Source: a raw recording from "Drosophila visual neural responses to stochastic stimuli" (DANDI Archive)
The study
The authors altered ion channel expression in single cell types of the fly motion-detection circuit and imaged the optic lobe of living flies viewing visual stimuli, to ask how input timing sets the speed tuning of motion detection. T4 (light edges) and T5 (dark edges) are direction-selective; Mi1 is one of the excitatory inputs to T4.

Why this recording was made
It is one of many across manipulated and control flies. This female overexpresses the potassium channel slowpoke in Mi1; T4 and T5 carry GCaMP6f, which brightens as calcium rises. Two-photon, 930 nm. Left: fluorescence, fixed contrast. Right: dF/F against each pixel's 25th percentile in this clip, -33.2% (black) to +357.9% (white), dim pixels damped. The clip covers 0 to 59.69 s (raw frames 1-780 of 12762), 4 raw frames averaged per frame, about 0.31 s each, assuming 13 Hz (the series header says 3 Hz, taken to be an error). Stored frames appear already motion-corrected, so black margins and jumps may appear; stripes or uniform flicker are probably stray stimulus light. Scale and orientation are not recorded, no structures are labelled, and bleaching is uncorrected. The session included sine-wave gratings, but stimulus content and times here are unknown. The clip was not chosen for its content and may be uneventful.

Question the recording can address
Does T4/T5 calcium signal change during this minute, and if so where and when?

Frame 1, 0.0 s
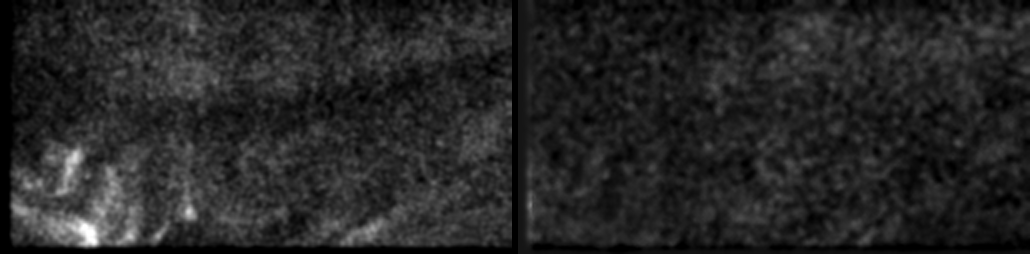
T4 and T5 neurons are the fly's first strongly direction-selective cells, and here GCaMP6f reports their calcium in a living optic lobe. From other work, T4 dendrites lie in the medulla and T5 dendrites in the lobula. Both send axons to the lobula plate, where four layers each receive cells tuned to one direction. T4 compares fast and delayed inputs from neighbouring points in visual space, and Mi1 supplies excitation about brightening. Slowpoke is a calcium-activated potassium channel, so extra copies in Mi1 should change how quickly its voltage recovers, and perhaps the speeds T4 prefers. T5 gets its main input from other cells, so it should be affected less directly.

At this moment the labelled neurons show no localized calcium response: dF/F is low and grainy throughout, close to each pixel's own low reference level, with only slightly raised patches that noise could explain. Resting fluorescence is diffuse, as expected of fine, intermingled neurites, and a darker band separates two dim regions. The bright, strand-like structures in one corner may be thicker neurites or densely labelled tissue, but their brightness could reflect more indicator as well as more calcium. One frame cannot identify lobula plate layers, separate T4 from T5, or show whether a stimulus is on.

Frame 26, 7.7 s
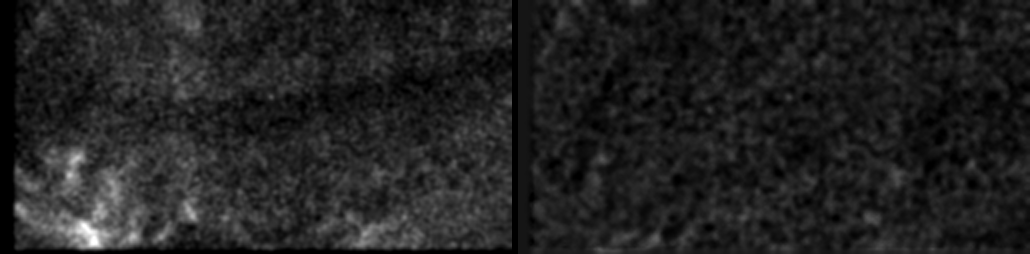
Most T4 and T5 neurites stay close to resting calcium over these 7.7 s, apart from one weak response. Neurites below the dark band, on the side away from the bright strands, brighten by 0.6 s, peak at about 0.9 to 1.5 s and fade over the next few seconds. They form a small arched patch ending in a compact spot that remains faintly visible to about 5 s and flickers again at 7.7 s. The patch also appears in raw fluorescence, so modest calcium entry is likely; decay over seconds is slow for GCaMP6f alone, so weak drive probably continues.

The broad, slight elevation at the start fades within about 2.5 s. It is present inside the dark band too, so stray light probably explains at least part of it.

Slivers of raised dF/F along the bright strands from 5.2 s coincide with slight changes in those strands' shape and position, so tissue movement probably explains them better than calcium entry.

Such quiet would fit a blank screen, or motion that most of these cells do not prefer. It cannot be attributed to slowpoke in Mi1, because stimulus timing is unknown.

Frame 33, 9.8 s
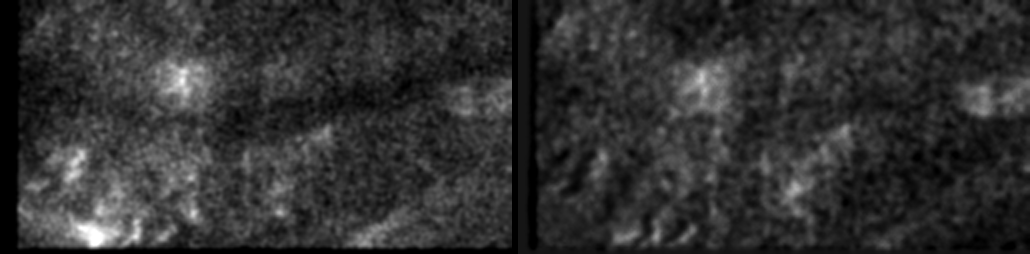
T4 and/or T5 neurons now give the clip's first strong calcium response. Calcium stays near rest through 8.6 s, then by 9.2 s rises in separate patches on both sides of the dark band. A compact cluster above the band strengthens steadily to 9.8 s, and another at the far end from the bright strands becomes clear by 9.5 s. These patches also brighten in raw fluorescence where tissue was dim, so tissue movement explains them poorly. A uniform glow rises at the same time even inside the dark band, probably stray stimulus light, but the patches stand well above it.

Below the band, the active zone shifts toward the bright strands within about 0.6 s, the first site fading as neighbouring neurites brighten. Because these neuropils are retinotopic, a moving edge or grating recruiting neighbouring columns in turn could produce this, and probably does, though the stimulus is unknown and the sequence brief. The slivers along the strands still look like movement. Nothing here separates T4 from T5 or shows an effect of slowpoke.

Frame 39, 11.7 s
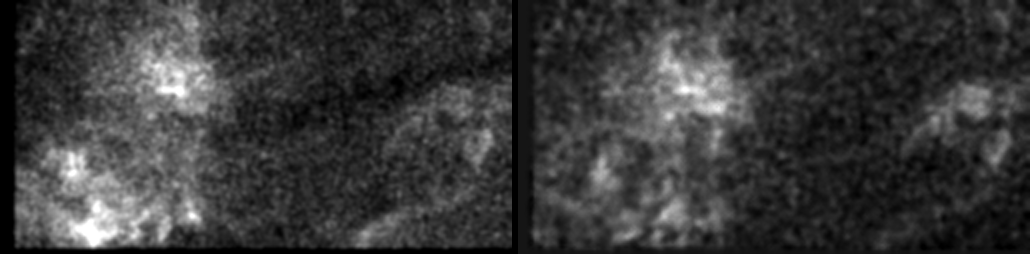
The T4/T5 neurites above the dark band complete one calcium transient and start a larger one. The compact cluster holds its peak to 10.2 s, fades through 10.8 s and is near rest by 11.1 s. Diffuse calcium signal returns around it at 11.4 s, and by 11.7 s it is stronger and wider than before. Probably influx stops and calcium is cleared, then renewed visual drive recruits more neighbouring neurites.

The far-end patch instead stays active throughout, spreading into an arc with a second spot by 11.7 s, so the sites do not rise and fall together. Below the band, the middle zone mostly fades by 10.5 s, without a continuous sweep toward the strands.

Neurites among the strands also brighten, first as a compact spot at 11.4 s and then more widely, toward the middle of the tissue, by 11.7 s. The strands shift by only about their own width, and the spot is several times brighter than the uniform stray-light veil, so this is probably calcium entry at one end of the retinotopic map, with movement distorting its outline. The second transient above the band rises alongside it, as if the same stimulus were entering both regions.

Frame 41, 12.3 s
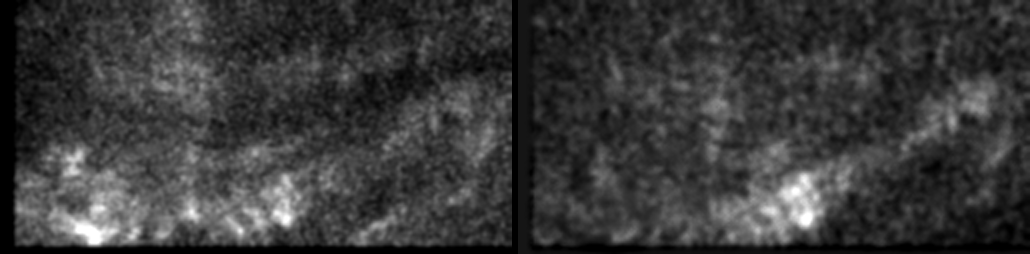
T4 and/or T5 activity now travels along the strip below the dark band, leaving the bright strands behind. Neurites next to the strands hold the strongest calcium at 12.0 s. By 12.3 s the peak lies farther toward the far end, while the first site has faded. A faint, oblique strip of signal links this hot spot to the far-end patch, which is still active but weaker. Above the band, the second transient is already falling at 12.0 s and is close to rest by 12.3 s, a drop fast enough to fit GCaMP6f decay once influx stops.

Successive recruitment of neighbouring retinotopic columns by a moving pattern probably explains this, beginning with the neurites among the strands at 11.4 s. The run is opposite to the shift near 9.5 s, which could mean a reversed stimulus or simply different cells responding. The strands stay nearly in place while previously dim neurites brighten, favouring calcium over sideways movement, although a focus shift may contribute.

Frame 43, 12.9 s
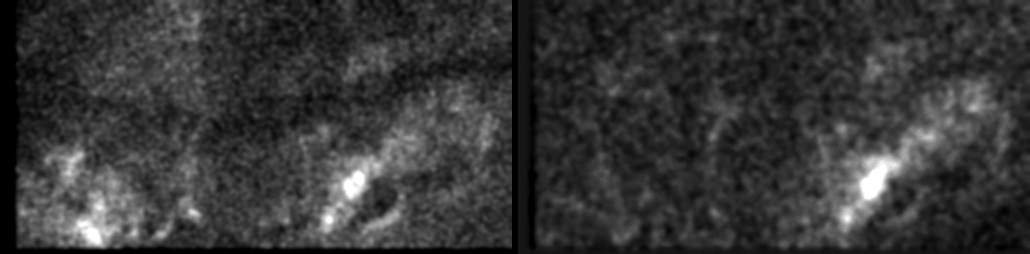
T4 and/or T5 activity keeps advancing along the strip below the dark band, away from the bright strands, and becomes the strongest calcium response so far. At 12.6 s the zone active at 12.3 s is dimming while a second cluster rises farther along. By 12.9 s the first zone is near rest, and the signal has narrowed to one intense spot at that second site, with a smaller spot trailing below it. A continuous band of weaker activity now reaches the far-end patch.

From 11.4 s, this makes an ordered sweep in which a typical site stays above half its peak for roughly 0.6 to 0.9 s. It strengthens the case for a moving pattern recruiting neighbouring retinotopic columns, since the strands hold their position while the response travels. The narrowing probably means fewer columns are driven at once, each more strongly. Above the band, only a faint patch toward the far end appears. It keeps step with the sweep below, so neurites there probably see the same pattern but are driven far less.

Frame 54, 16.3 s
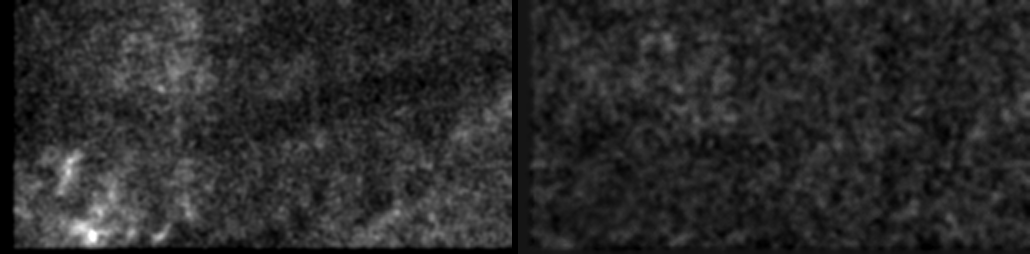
The T4/T5 sweep below the dark band finishes its run across the visible tissue. By 13.5 s the intense site of 12.9 s has lost most of its calcium, while the strongest activity lies at the far end, reaching the edge of the imaged area at 13.8 s, with a weaker patch across the band. This continues the earlier direction of travel and adds support for a moving pattern driving neighbouring columns in turn. By 14.2 s most of that signal has gone too. So rapid a fall probably means that influx stopped and calcium was cleared, though a focus shift could exaggerate it.

Two places do not settle with the strip. At the far edge, calcium keeps returning, most clearly at 15.4 s, and is low by 16.3 s. Above the band, on the strand side, a diffuse rise peaks at 14.8 to 15.1 s and then weakens without fully disappearing. Both show in raw fluorescence and exceed the uniform glow that has lasted since about 9 s, so continued local drive is likely. The thin neurite beneath the strip changes only slightly, probably through movement. Whether the moving pattern stopped or simply left this part of visual space is unknown.

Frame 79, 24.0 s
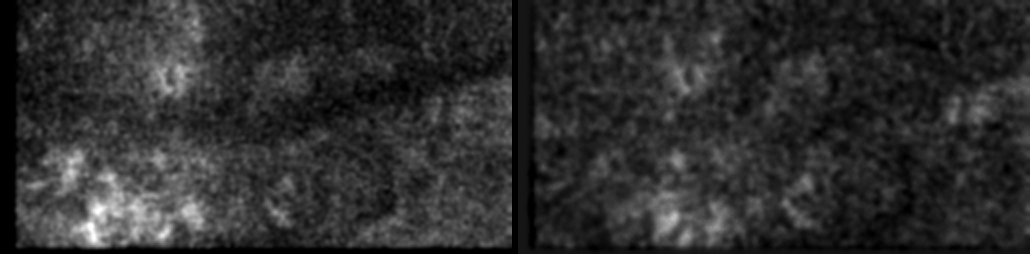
T4 and/or T5 neurons along the strip rest until about 23 s, while neurites above the dark band, on the strand side, stay active and a new sweep then begins among the strands. Above the band, a diffuse rise at 16.9 s gives way to compact sites that peak at 17.5 to 18.5 s. The far edge brightens again at about 18.2 to 18.5 s. These signals weaken through 20.3 s and are near rest by 21.5 s, then return above the band at 22.2 to 22.8 s. Their recurrence in the same few places, above the uniform glow, suggests the same neurites receive repeated or continuing drive.

At 23.4 s the cluster above the band strengthens and calcium rises at the upper part of the strands. By 23.7 s an intense patch lies among the strands. By 24.0 s activity has spread to the next tissue toward the middle, including a curved cluster beyond the strands, while the far-end strip and a patch above the band are weakly raised. The bright site steps away from the strands in order, so renewed drive to successive retinotopic columns explains it better than refocusing, although the strands also change shape.

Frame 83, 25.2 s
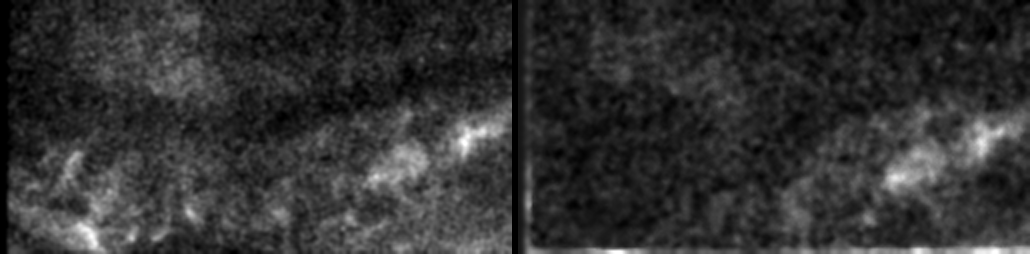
T4 and/or T5 neurons complete a second ordered sweep below the dark band, again travelling from the strand side toward the far end. The strongest calcium lies beside the strands at 24.3 s and farther along at 24.6 s. It weakens to a small, more distant spot at 24.9 s, then appears as two intense patches near the far end by 25.2 s, when the starting zone is near rest. A moving pattern recruiting neighbouring retinotopic columns probably explains this. The repeated direction strengthens that reading, and so does the path: the most active neurites lie at about the same distance from the dark band as in the first sweep. Two sweeps about 12 s apart do not establish a period.

A weaker band runs alongside, nearer the dark band, at 24.3 to 24.6 s, perhaps neurites in another layer sharing the same drive. The cluster above the band fades without joining the sweep.

The image shifts slightly from 24.9 s, so the weak moment there may be partly focus, and the bright lower rim is a registration edge.

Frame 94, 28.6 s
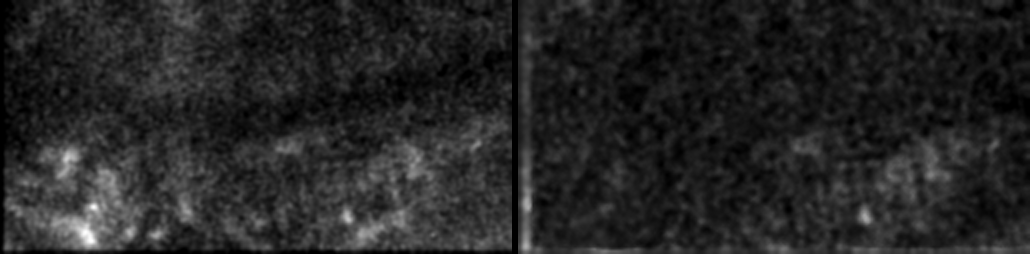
T4 and/or T5 neurons wind down from the second sweep, but more slowly than after the first. The two intense far-end patches stay strong to 25.5 s and lose much of their calcium by 25.8 s, yet a weaker response persists in an arched zone below the band, still clear at 28.0 s and only faint at 28.6 s. GCaMP6f usually decays faster than this, so these columns probably keep receiving weak drive. The uniform glow fades between about 25 and 29 s, as if the stimulus screen were darkening. Darkening could therefore be what drives them, though this is a guess.

Above the dark band, calcium rises again at 25.5 s, narrows to a compact cluster at 26.5 s, then fades by 28.0 s. A rise there also followed the first sweep, so the two neuropil regions may be driven at different phases of the stimulus, but two cases are weak evidence.

A small arched neurite beside the band brightens at 27.1 to 27.4 s, and an oblique strip nearer the strands at 28.0 s. Both weaken quickly, and shape changes in fine processes nearby suggest tissue movement contributes. No new sweep appears by 28.6 s.

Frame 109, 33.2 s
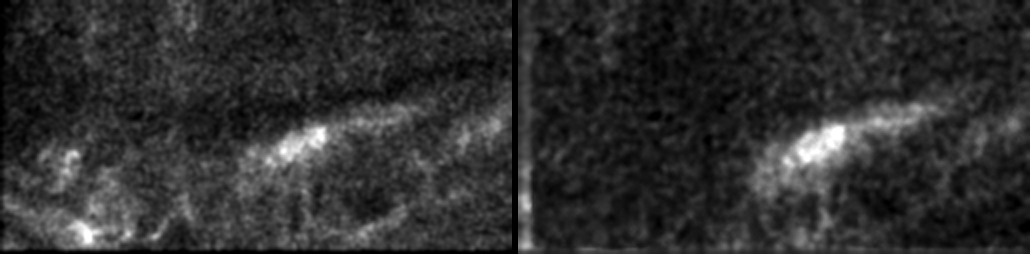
T4 and/or T5 neurons rest for about 3 s, then give a third strong response that travels the opposite way, from the far end toward the bright strands. Residual calcium fades by about 30 s, except in one small spot below the strip that weakens slowly through 31.7 s. Signal enters at the far end on both sides of the gap at 32.0 s. By 32.6 s two roughly parallel bands are active there, with a fainter oblique process beneath. By 33.2 s the strongest calcium has moved strandward along the band bordering the dark gap, leaving a weaker tail behind it, while the other band has largely faded. The strands barely move, so tissue shift explains this poorly.

A pattern moving in the reverse direction probably recruits the columns in opposite order. The active band also lies only about half as far from the gap as the path of the two earlier sweeps. In other work, T4 and T5 terminals responding to the four cardinal directions lie in separate adjacent lobula plate layers (PMC5047565), so the two paths could be such layers, though nothing here labels them. Above the gap, the far-end neurites respond only briefly, to about 32.6 s, and the strand side stays near rest.

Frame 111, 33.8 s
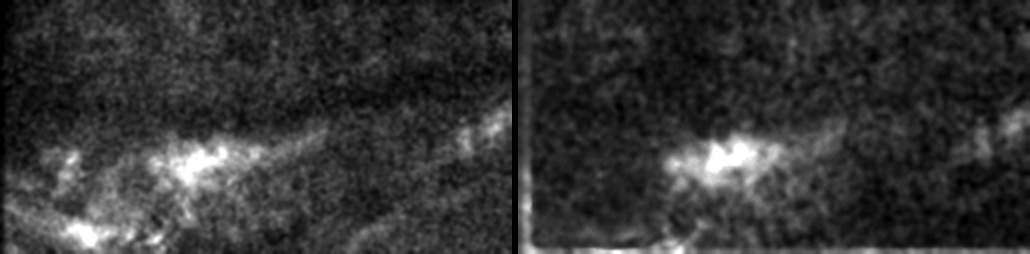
The T4/T5 response keeps travelling along the band bordering the dark gap toward the bright strands, at a roughly even pace. The strands stay in place while previously quiet neurites between them and the old hot spot light up, so this is calcium spreading to new sites rather than tissue sliding. At 33.5 s one compact spot stands out at the front, perhaps a single axon terminal or a few clustered ones. By 33.8 s the strongest zone lies beyond it and is broader, while the sites active at 33.2 s have fallen to a faint tail. This extends the reversed sweep and supports a moving pattern recruiting neighbouring columns in turn, each briefly.

The far-end patch, weak at 33.5 s, brightens again by 33.8 s. A following grating bar could be starting there, but one rise cannot show that. The slivers around the thin neurite beneath the strip accompany its changing shape, so movement probably explains them. Above the gap, neurites remain near rest.

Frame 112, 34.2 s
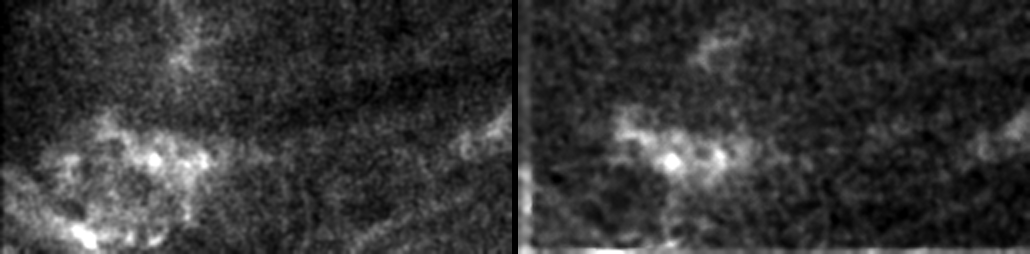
The T4/T5 sweep moves on toward the bright strands, but weaker and more broken up. The neurites that formed its faint leading edge at 33.8 s now hold the strongest calcium, while the former hot zone has dropped to one small bright spot in a dimmer surround and its tail is near rest. A new front reaches the tissue bordering the strands, so columns are still probably being recruited in turn. Splitting into spots could mean that separate terminals are decaying at different rates, but the strands and nearby outlines also change shape, so a focus shift may contribute.

Above the dark gap, a faint branching patch rises on the strand side, ending the quiet there. It also appears in raw fluorescence, so weak calcium entry is plausible, perhaps because this neuropil is driven at another phase of the stimulus. The far-end patch stays active without advancing, so a following sweep is not yet supported.

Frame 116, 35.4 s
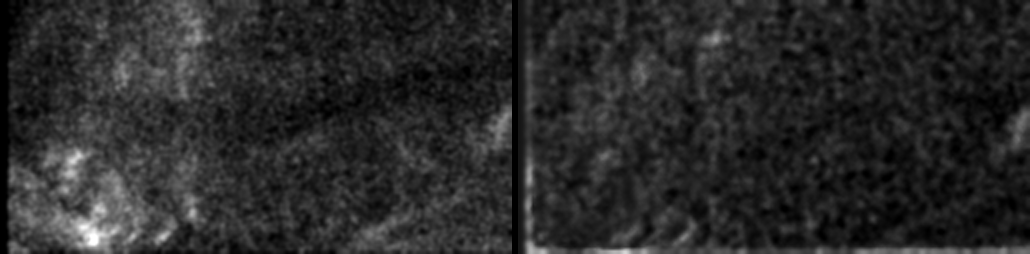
The T4/T5 response makes one last step of its reversed sweep, then collapses to near rest. By 34.5 s the strongest calcium sits in two joined clusters between the dark gap and the bright strands, beyond the hot spot of 34.2 s, which has already dimmed. The tissue shifts slightly here, but far less than the response advances, so recruitment of further columns remains the better reading. The signal is weak and diffuse by 34.8 s and almost gone by 35.1 s, leaving a small fading spot. Drive to these columns has probably ended and calcium is being cleared, though a focus change could sharpen the drop.

Above the gap, the branching patch peaks as a compact spot at 34.5 s and then falls to about half by 35.1 to 35.4 s, still clearly above its level before the sweep. These neurites therefore probably keep some drive after the strip has lost it. The response overlaps the sweep's end, so the two regions do not strictly alternate.

The far-end patch stays active but shrinks to the imaged edge without advancing, weakening the idea of a following grating bar.

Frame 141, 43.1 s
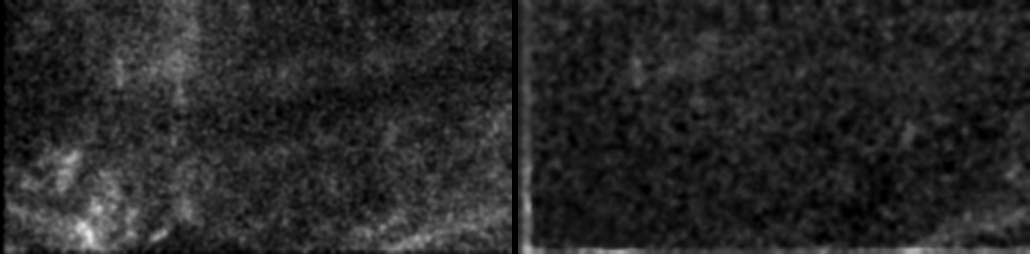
The T4/T5 neurons along the strip stay close to resting calcium after the reversed sweep, while neurites at the far end and above the gap remain active for most of this interval. The far-end patch, reduced at the imaged edge at 35.4 s, strengthens by 36.0 s, weakens at 37.2 s and forms a compact spot at 37.5 to 38.5 s. It is near rest by 40.0 s, then flashes again at 40.3 s and more strongly at 42.2 s, and is weak at 43.1 s. The strip's columns each responded only briefly, so this probably reflects repeated local drive. The patch never advances strandward, so a following grating bar remains unsupported.

Above the dark gap, one site on the strand side peaks at 37.8 s. Its neighbour peaks at 39.1 s and stays raised throughout, and a diffuse patch rises at 41.8 s. The uniform glow also persists, but these sites exceed it by far, so sustained, unsynchronized calcium entry is likely.

The thin neurite beneath the strip stands out from about 41 s, but its shape and position change too, so movement or refocusing probably explains this better than calcium.

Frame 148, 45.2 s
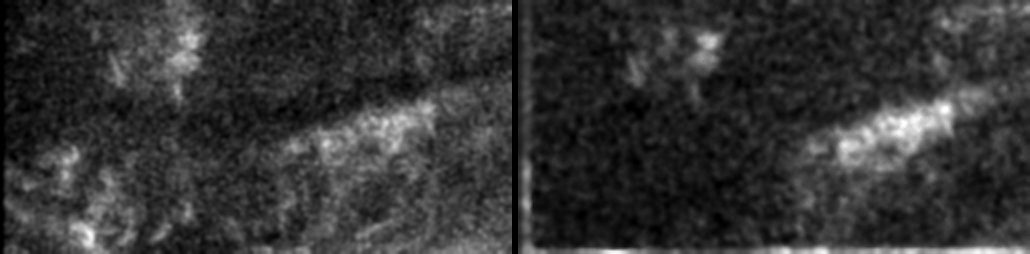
T4 and/or T5 neurons begin a fourth strong response, again travelling from the far end toward the bright strands, along the same band bordering the dark gap as the reversed sweep near 33 s. The strip is near rest through 43.7 s. Calcium rises at the far end at 44.3 s, reaches inward at 44.6 s, and by 45.2 s fills a long, intense stretch while the far end dims. The strands barely move and raw fluorescence rises too, so a pattern moving in that direction probably recruits retinotopic columns in turn. Return to the same band in the same order strengthens the idea of a direction-selective layer, though the stimulus is unknown.

Across the gap, far-end neurites brighten briefly with the onset, then weaken. The strand-side cluster rises earlier, from 43.7 s, and stays active, unlike during the start of the third sweep, so these neurites probably receive separately timed drive. The thin neurite beneath the strip mainly shifts position.

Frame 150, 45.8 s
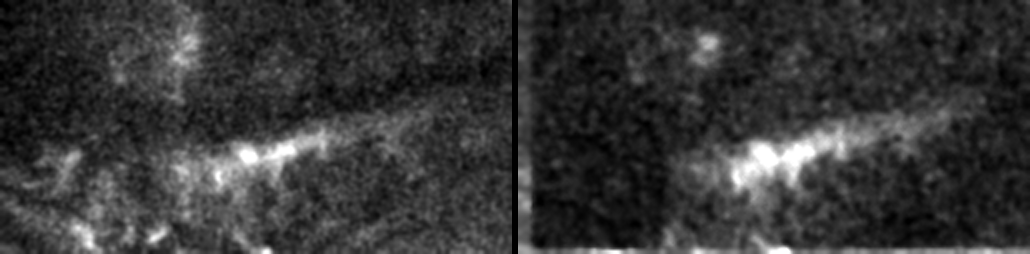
The fourth T4/T5 sweep keeps advancing toward the bright strands and grows stronger at its front. At 45.5 s calcium enters neurites that were quiet at 45.2 s, and by 45.8 s those sites are more intense and a further cluster has joined them, while the far-end part fades to a graded tail. Short stubs on the band's lower side stay in nearly the same places as activity passes, which argues for recruitment of successive columns rather than sliding tissue. The stubs are probably axon branches entering the active layer, so calcium may rise in the incoming process as well as its terminals, though single cells cannot be resolved. The tail is longer than in the third sweep, perhaps because more columns are driven at once.

Above the gap, the far-end activity is gone and the smaller strand-side patch fades, but its neighbour stays active. A curved process that appears abruptly at the lower edge at 45.5 s, then dims, probably shifted into view or focus rather than responding.

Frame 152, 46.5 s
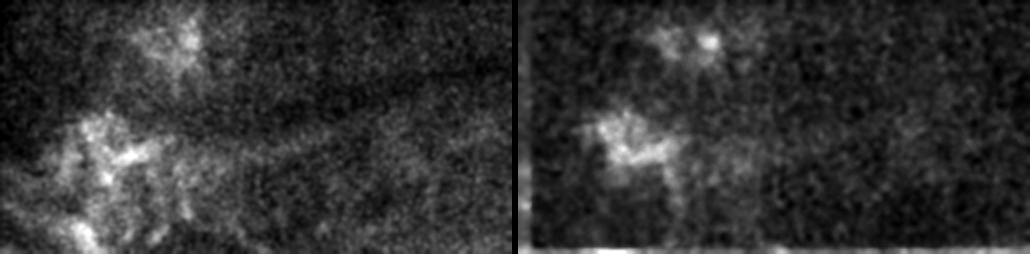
The fourth T4/T5 sweep reaches the tissue bordering the bright strands, leaving the rest of the band near rest. At 46.2 s calcium falls along the whole intense stretch while a weak front extends strandward. By 46.5 s the strongest signal is a branched cluster beyond that front, where dF/F was low at 45.8 s. Other landmarks move far less than the response, so recruitment of the next columns is more likely than sliding tissue. The third sweep also ended in clusters between gap and strands, so the same retinotopic path is probably being followed.

The band's abrupt drop fits rapid calcium clearance once drive passes, but the overall dimness at 46.2 s may partly be a focus change. A thin process running down from the front brightens then and fades by 46.5 s. It may be an axon feeding the active terminals, briefly loaded with calcium, or one passing through focus.

Above the gap, the compact site persists and its strand-side neighbour rises again, supporting separately timed drive.

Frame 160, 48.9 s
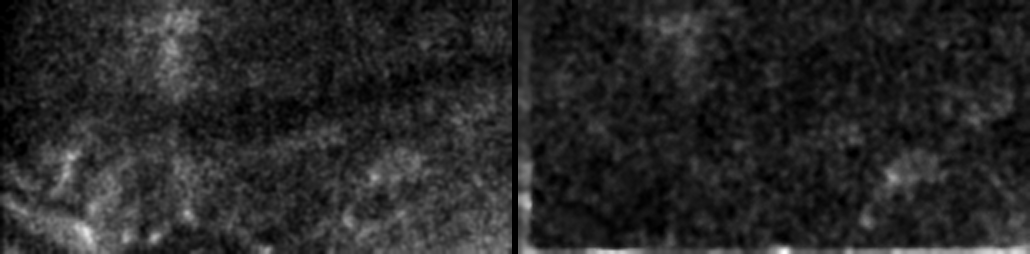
The fourth T4/T5 sweep takes a last step past the dark gap's strand-side end, then dies away over about 2 s. At 46.8 s the branched cluster is still strong but dimming at its trailing arm, while a new patch appears beyond its leading side, so a few more columns are probably recruited, although nearby outlines shift too. By 47.4 s most of the calcium signal is lost. A weak remnant in the same place lingers through 48.0 s and is near rest by 48.9 s. The fast drop then slow tail could reflect drive ending while GCaMP6f decays, perhaps with slight residual input.

Above the gap, the two sites blur into one diffuse patch that extends toward the gap by 47.4 s, outlasts the sweep through 48.0 s, then weakens, again consistent with separately timed drive.

Toward the far end, a faint spot appears at 48.0 s, and an arched process below the band brightens from 48.6 s. It also stands out in raw fluorescence, so weak calcium entry or refocusing are both possible; no new sweep is established.

